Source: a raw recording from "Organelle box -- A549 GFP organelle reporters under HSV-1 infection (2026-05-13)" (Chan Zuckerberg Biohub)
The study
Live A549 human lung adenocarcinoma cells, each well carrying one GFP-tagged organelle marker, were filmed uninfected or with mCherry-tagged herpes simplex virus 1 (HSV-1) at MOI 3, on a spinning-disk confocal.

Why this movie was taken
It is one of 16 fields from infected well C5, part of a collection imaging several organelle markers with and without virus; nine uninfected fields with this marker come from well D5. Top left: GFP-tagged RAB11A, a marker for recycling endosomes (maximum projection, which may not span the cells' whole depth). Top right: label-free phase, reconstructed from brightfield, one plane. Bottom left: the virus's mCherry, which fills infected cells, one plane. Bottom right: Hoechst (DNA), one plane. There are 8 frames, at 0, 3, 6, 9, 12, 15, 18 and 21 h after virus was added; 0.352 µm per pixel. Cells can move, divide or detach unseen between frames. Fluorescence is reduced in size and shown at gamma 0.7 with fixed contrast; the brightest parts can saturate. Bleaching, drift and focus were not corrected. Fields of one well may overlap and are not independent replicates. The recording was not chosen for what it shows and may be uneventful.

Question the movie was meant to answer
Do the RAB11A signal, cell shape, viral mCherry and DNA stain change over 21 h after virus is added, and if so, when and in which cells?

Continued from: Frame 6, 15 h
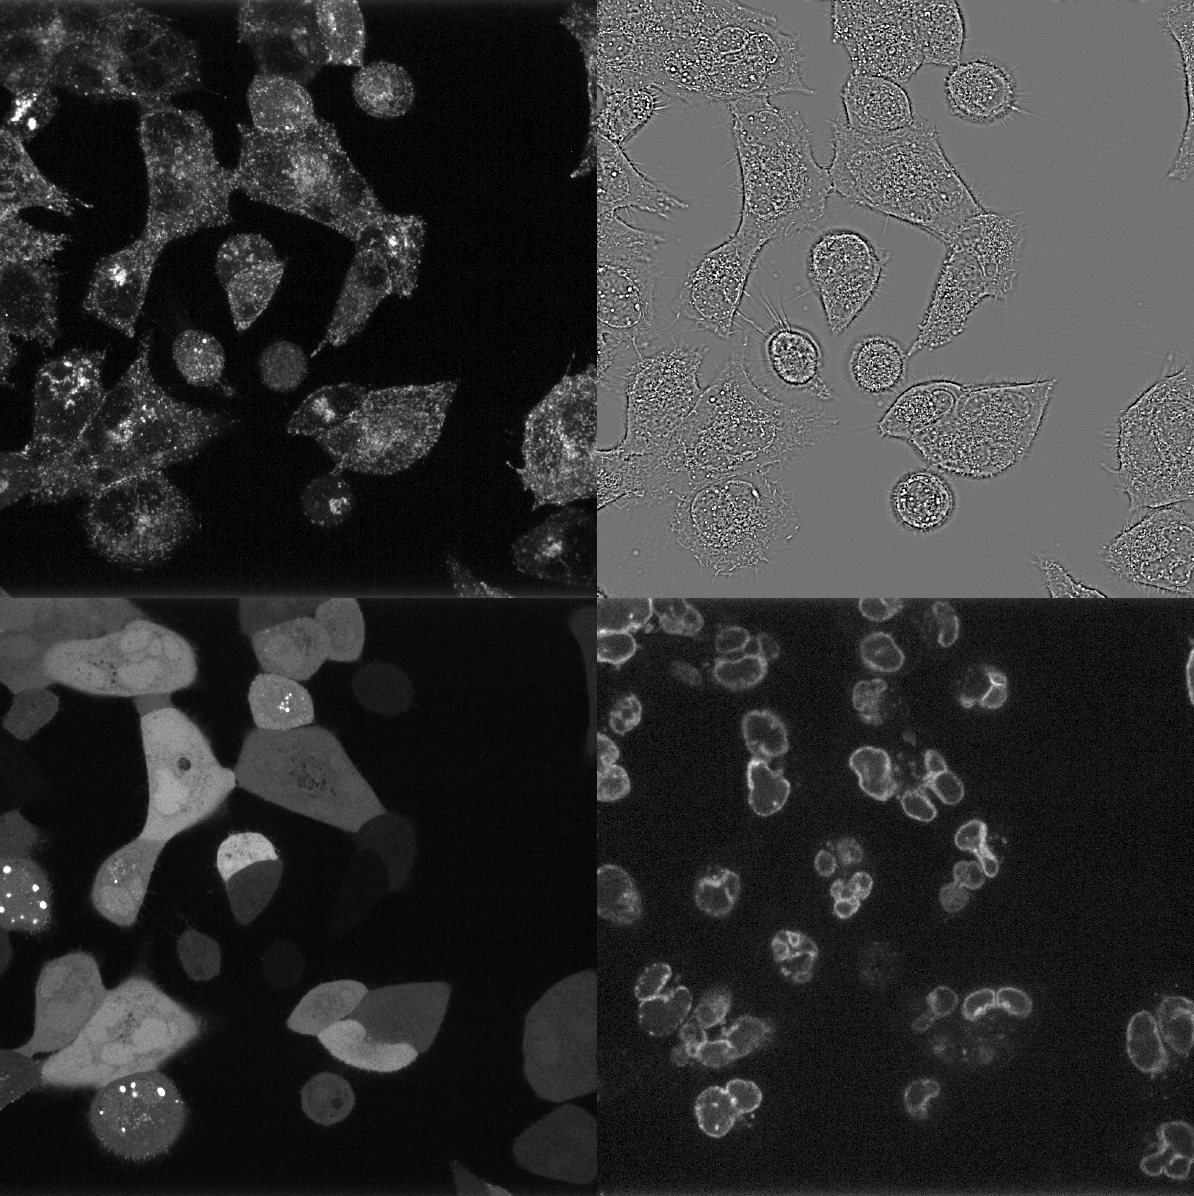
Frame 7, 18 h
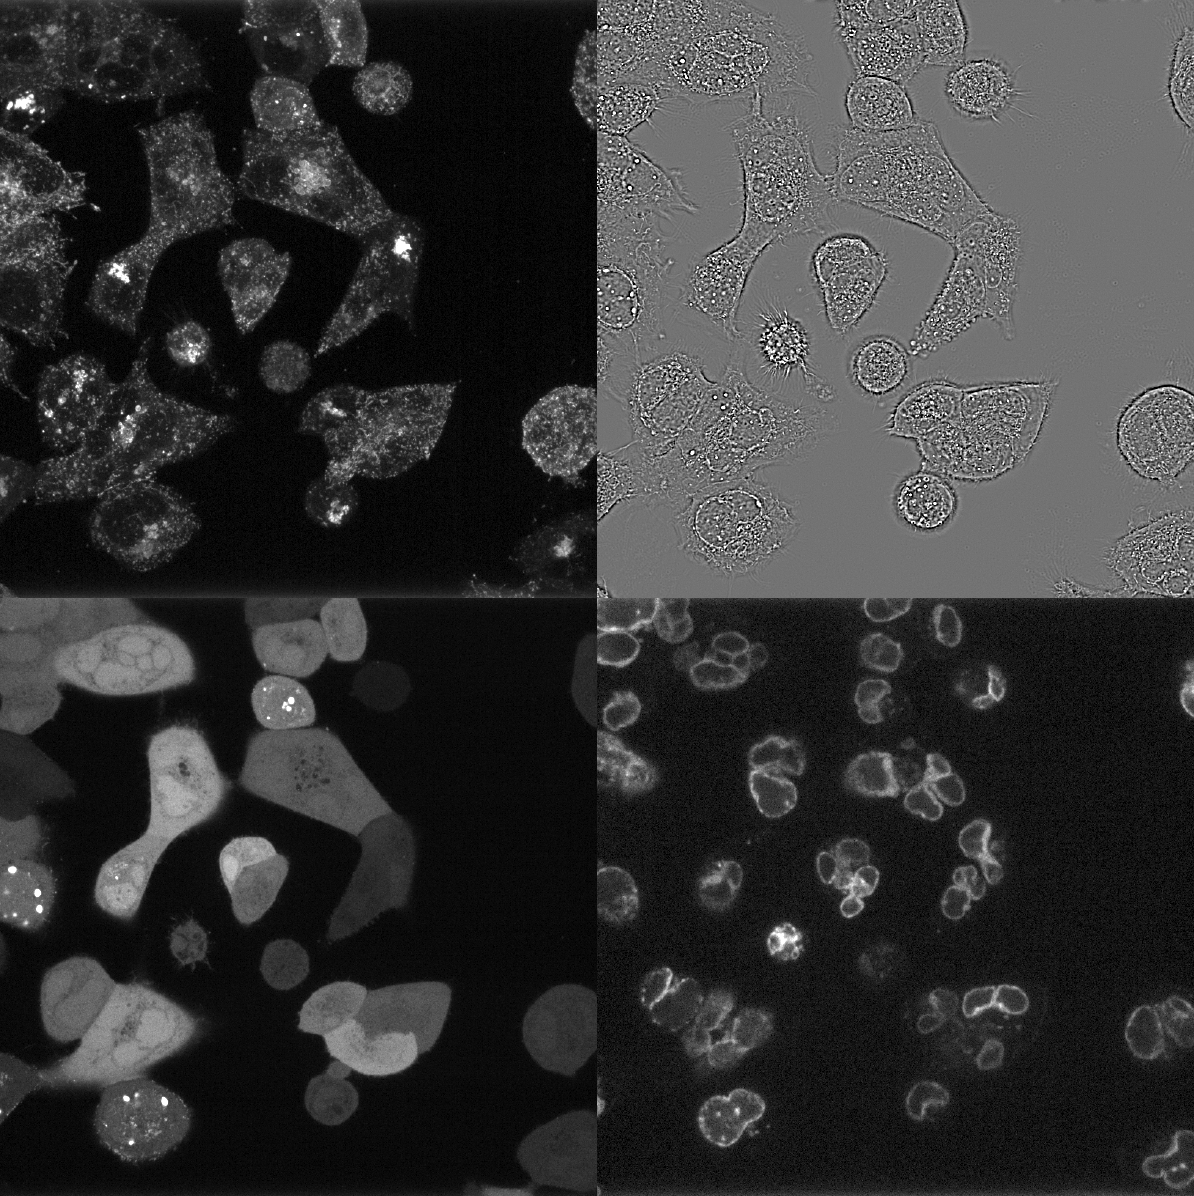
Infection has reached nearly every traceable cell. The dimmest neighbours are catching up while the brightest level off: mCherry has about doubled in grey level in the teardrop's late partner and changed little in the bright one. Their border stays sharp, so delayed expression fits better than mixing. Two touching, formerly dim cells now match closely in mCherry, but they have not fused: a boundary remains in phase, and only one holds a brilliant RAB11A cluster, its cytoplasm nearly cleared of puncta, while the other stays punctate throughout.

In the large spread cell the RAB11A cluster has tightened and now resolves into rings, roughly 2–3 µm across, with mCherry-excluding interiors. Recycling endosomes there have probably swollen or fused into vacuoles, rather than simply gathered.

The cell that collapsed by 15 h has shrunk into a spiky ball with bright, compacted Hoechst, probably dying, though retained mCherry suggests its membrane has not ruptured. By contrast, the smooth sphere suspected of dying has gained mCherry, so it was alive and its faint Hoechst was probably out of focus. A large spread cell has newly rounded with little mCherry change, so rounding still does not follow reporter level.

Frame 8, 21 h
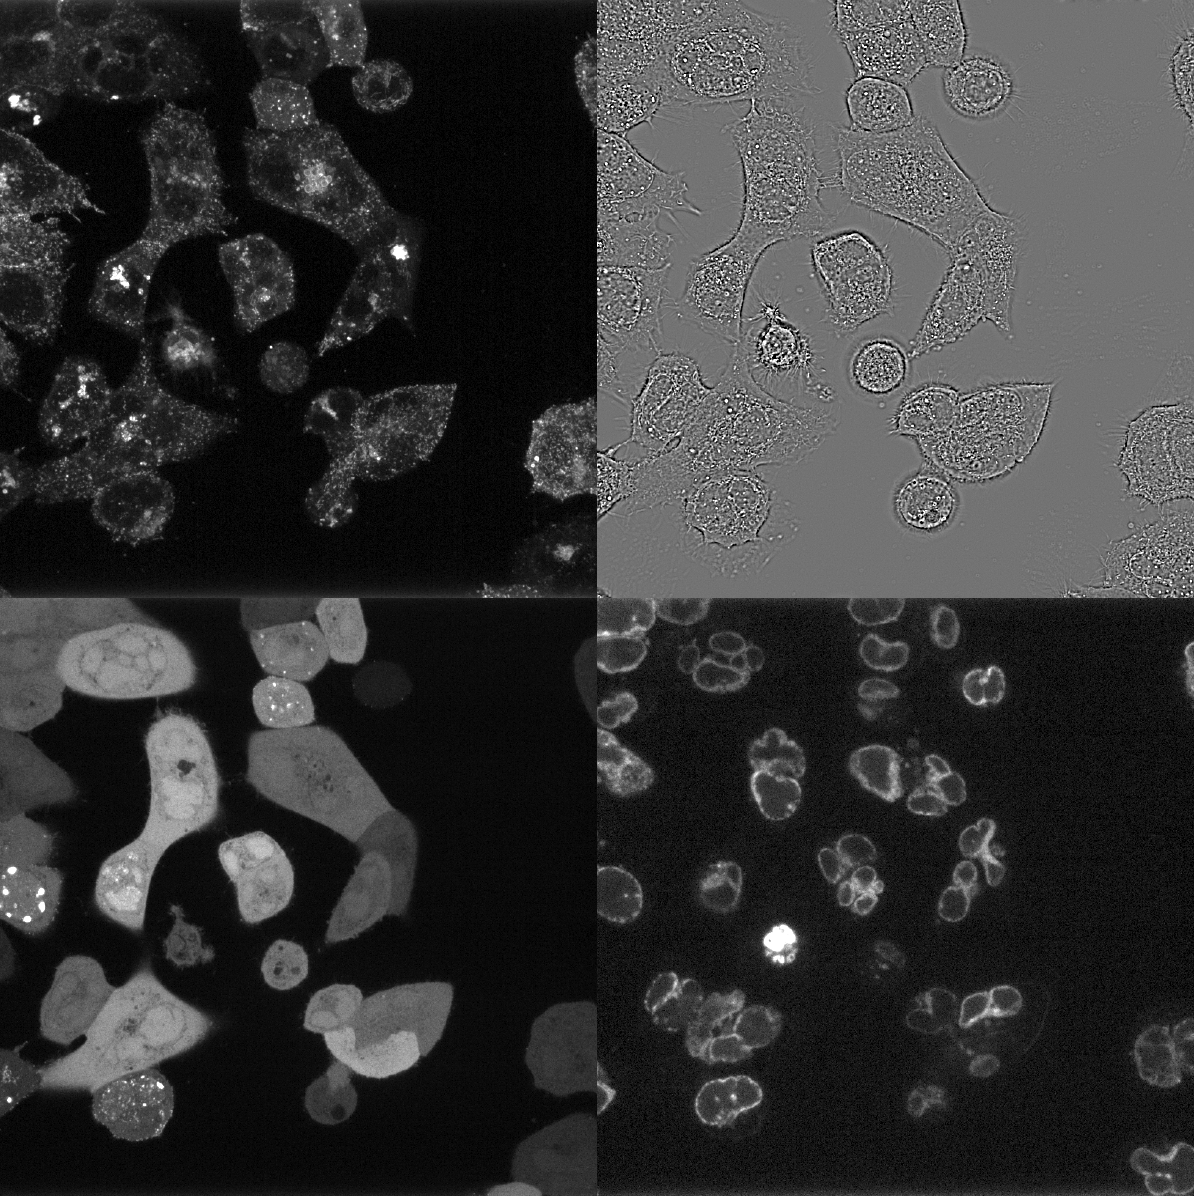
Infection is now late and still asynchronous, with late cells catching up while early expressers plateau. In the teardrop-shaped pair the late partner nearly matches its neighbour, and the smooth sphere has gained more mCherry while acquiring dark vacuoles. In the touching pair that matched at 18 h, the later cell has overtaken its neighbour across a sharp border.

The spiky, shrunken cell is advancing toward death: its Hoechst has condensed into intense clumps and its outline has become ragged, probably apoptosis-like. It still holds mCherry, so gross rupture is unlikely. The large cell that rounded by 18 h has partly re-spread, again showing that rounding is reversible.

RAB11A clusters persist in several spread cells, still as rings around mCherry-excluding vacuoles in the clearest one, and new clusters are forming in late cells whose mCherry has just risen. The isolated round cell has instead dispersed its cluster, although a RAB11A-rich process from the neighbouring group now overlies it, so gathering is not a uniform endpoint.

The mCherry-excluding compartment in the bright tall cell has enlarged. In one cell the few large nuclear mCherry bodies have given way to many smaller ones, still mostly within the Hoechst outline, suggesting breakup or a shifted focal plane. Hoechst rims persist.

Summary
HSV-1 takes over the nucleus, makes its genome there and acquires its envelope from cytoplasmic membranes, while RAB11A marks endosomes that normally return membrane to the surface. At 0 h RAB11A is mostly scattered puncta with some juxtanuclear pools, and no viral mCherry is visible. By 6 h the island has contracted and broken apart, often before cells show reporter, and faint mCherry marks a few cells. Two of these already have Hoechst rims around dark interiors, probably chromatin displaced by viral replication compartments. mCherry occupies about half the cell-covered area by 9 h and reaches nearly every traceable cell by 18 h. Many nuclei show rims from 12 h. RAB11A forms threads in some dim cells at 9 h, then condenses into bright juxtanuclear clusters in several mCherry-positive cells, outlining swollen vesicles in one by 18 h. Several contracted cells re-spread. One cell collapses by 15 h and has clumped, intense Hoechst by 21 h, probably dying.

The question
Largely answered for this field. All four signals change. Shape changes first, with gaps at 3 h and widespread contraction at 6 h; cells cover 76% of the field at 0 h and 43% at 21 h, whereas two uninfected fields close their gaps (74–87% to 98–100%). Contraction is partly reversible and does not follow mCherry level. mCherry appears at 6 h in a few cells, is widespread by 9–12 h, and rises in late cells through 21 h. Hoechst rims begin clearly at 6 h in two mCherry-positive cells and become common by 12 h; uninfected nuclei do not develop them. RAB11A clustering grows from 12 to 21 h in some mCherry-positive cells, often as their reporter rises: the brightest 1% of cell pixels holds 5% of the RAB11A signal at 0 h and 8% at 21 h, with no rise in the uninfected fields. Single foci and threads also occur uninfected, so they are not diagnostic, and a second infected field showed a smaller rise. Hoechst and RAB11A dim in uninfected fields too, so dimming is not evidence of viral loss. Well and inoculum effects cannot be separated from virus here.

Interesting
1. RAB11A gathers where small compartments exclude mCherry in two large spread cells, and in one it forms rings roughly 2–3 µm across around them (15–21 h). Recycling endosomes may swell or fuse there. Rab11 is needed for HSV-1 envelopment in other work (PMC8262985), but these vacuoles could equally be stalled traffic. The rings are clear in one cell; the function is speculative. Correlative electron microscopy with capsid and glycoprotein labelling would test it.

2. Touching cells keep sharp mCherry borders while a dim or dark partner brightens hours later, as in the teardrop-shaped pair (12–21 h). Onset can vary by more than 3 h between cells in other work (PMC5671993). The delay could reflect fewer incoming genomes, slower silencing escape, or later spread from the neighbour. I am confident there is no free mixing, but not of the cause. Counting incoming genomes, and blocking secondary spread with neutralising antibody, would separate these.

3. Large mCherry bodies appear inside or against the nucleus in two cells (12–15 h), after fine nuclear granules at 9 h; another infected field shows similar nuclear bodies, and one rounded cell here has bodies beside its nucleus. They could be aggregated viral reporter: some fluorescently tagged HSV-1 capsid proteins aggregate in nuclei (PMC3432071), but how mCherry is carried by this virus is not stated. The nuclear position is fairly clear, though only one plane was imaged. Z-stacks with capsid, replication-protein and nuclear-body labelling would distinguish the possibilities.

